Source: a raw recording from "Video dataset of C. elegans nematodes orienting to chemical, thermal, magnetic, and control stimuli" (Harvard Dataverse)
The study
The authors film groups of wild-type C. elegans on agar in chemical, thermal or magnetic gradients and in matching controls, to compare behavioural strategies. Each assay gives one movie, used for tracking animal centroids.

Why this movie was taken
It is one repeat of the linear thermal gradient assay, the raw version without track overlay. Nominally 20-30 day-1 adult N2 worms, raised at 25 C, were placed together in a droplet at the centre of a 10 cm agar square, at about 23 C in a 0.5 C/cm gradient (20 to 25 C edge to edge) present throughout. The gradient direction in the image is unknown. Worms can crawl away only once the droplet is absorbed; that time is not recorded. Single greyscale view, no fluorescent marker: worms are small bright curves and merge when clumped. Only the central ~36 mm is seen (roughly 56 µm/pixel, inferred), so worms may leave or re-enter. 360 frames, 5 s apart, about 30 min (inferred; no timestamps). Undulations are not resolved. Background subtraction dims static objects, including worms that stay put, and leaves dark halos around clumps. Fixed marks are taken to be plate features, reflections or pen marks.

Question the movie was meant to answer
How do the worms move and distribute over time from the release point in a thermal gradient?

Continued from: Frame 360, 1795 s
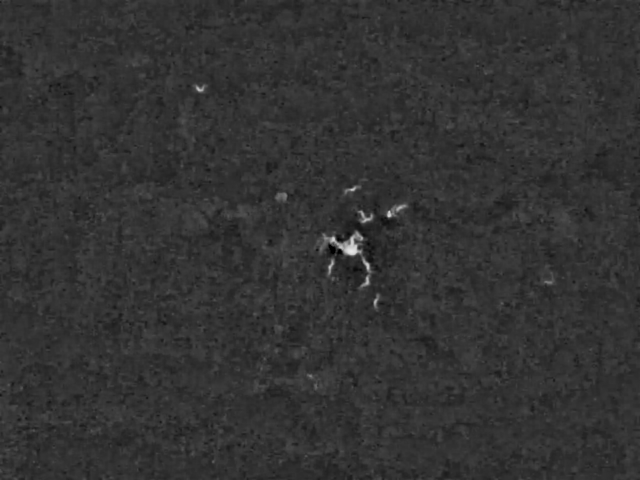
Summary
Crawling *C. elegans* alternate forward runs with reversals and sharp turns. AFD thermosensory neurons can bias this turning, as known from other work, but contact, chemical or moisture cues may compete with them.

At 0-55 s, scattered worms ran at about 0.1-0.2 mm/s on differing headings and turned often. By 150 s most had gathered into two clumps. From about 200 s worms crossed one by one from the left clump to the other, about 3 mm away, and by 560 s all nearby animals had joined it. That aggregate stayed in place to about 950 s, with brief excursions of 1-2 mm that returned. From 955 s worms stayed free longer, and by 1130-1165 s the clump opened, releasing animals to all sides. Many were compact at 1220 s, then resumed crawling.

From 1235 s to 1795 s, worms left, searched within several millimetres and often returned, while the core cycled through knots, rings and strings. A few animals travelled farther, and at least two came in from beyond the view. The group ended centred near its release point.

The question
This movie answers the question partly. It shows how the worms redistributed: early scatter (0 s), clumping (150 s), release around the core (1220 and 1340 s), then a persistent core with a few distant animals (1795 s). In sampled frames, roughly 80-100% of the worm signal lay within 5 mm of the core. Movement combined short runs, turns and returns, with no sustained group drift.

It does not show whether the gradient shaped this. The gradient's direction is unknown, most animals sampled only a few tenths of a degree, clumping hid individuals, and some worms crossed the view's edge. The lower-right spread near 1660 s was fed from several directions, including a worm from outside the view, and mostly reversed. In two no-stimulus controls a group also persists at the release point for many minutes and then loosens, so that pattern needs no thermal gradient. A weak AFD-guided bias remains possible; in one laboratory's assays, worms below their cultivation temperature showed none (PMC1450292). Testing it needs the known axis, full-plate tracks and all matched controls.

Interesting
First, N2 worms, usually solitary on food, gathered repeatedly at one site and moved between clumps to do so. Residual food, moisture, pheromone or touch could retain them; indole ascarosides aggregate N2 in other work (PMC3254649). The clumping is clear; the cause is not. Test washed versus unwashed worms, a worm-free droplet, ascaroside-deficient *daf-22* mutants and touch-defective *mec-4* mutants, with and without a gradient.

Second, about six of eight free worms were compact together at 1220 s, against roughly one in six in the surrounding minutes, and most reopened within 5-10 s. A shared vibration could have triggered reversals and omega turns, as taps do in other assays. High fractions recur later (for example near 1390 and 1430 s), so chance is a fair alternative. I am fairly sure of the coincidence, but unsure of a trigger. Faster filming with a vibration sensor, controlled taps and *mec-4* mutants would test it.

Third, retention broke down abruptly near 1100 s, then returned partially. Three repeats also stayed clumped at first and then shed worms, beginning anywhere from about 750 to 1300 s. This could reflect drying, or a shift from local search to dispersal, which other work places at roughly 15 minutes off food (PMC4358340), although a stochastic model explains such switches without distinct states (PMC12310198). I am confident about the opening, less so about its cause. Vary humidity and pre-assay starvation independently, and compare release times across all repeats and controls.

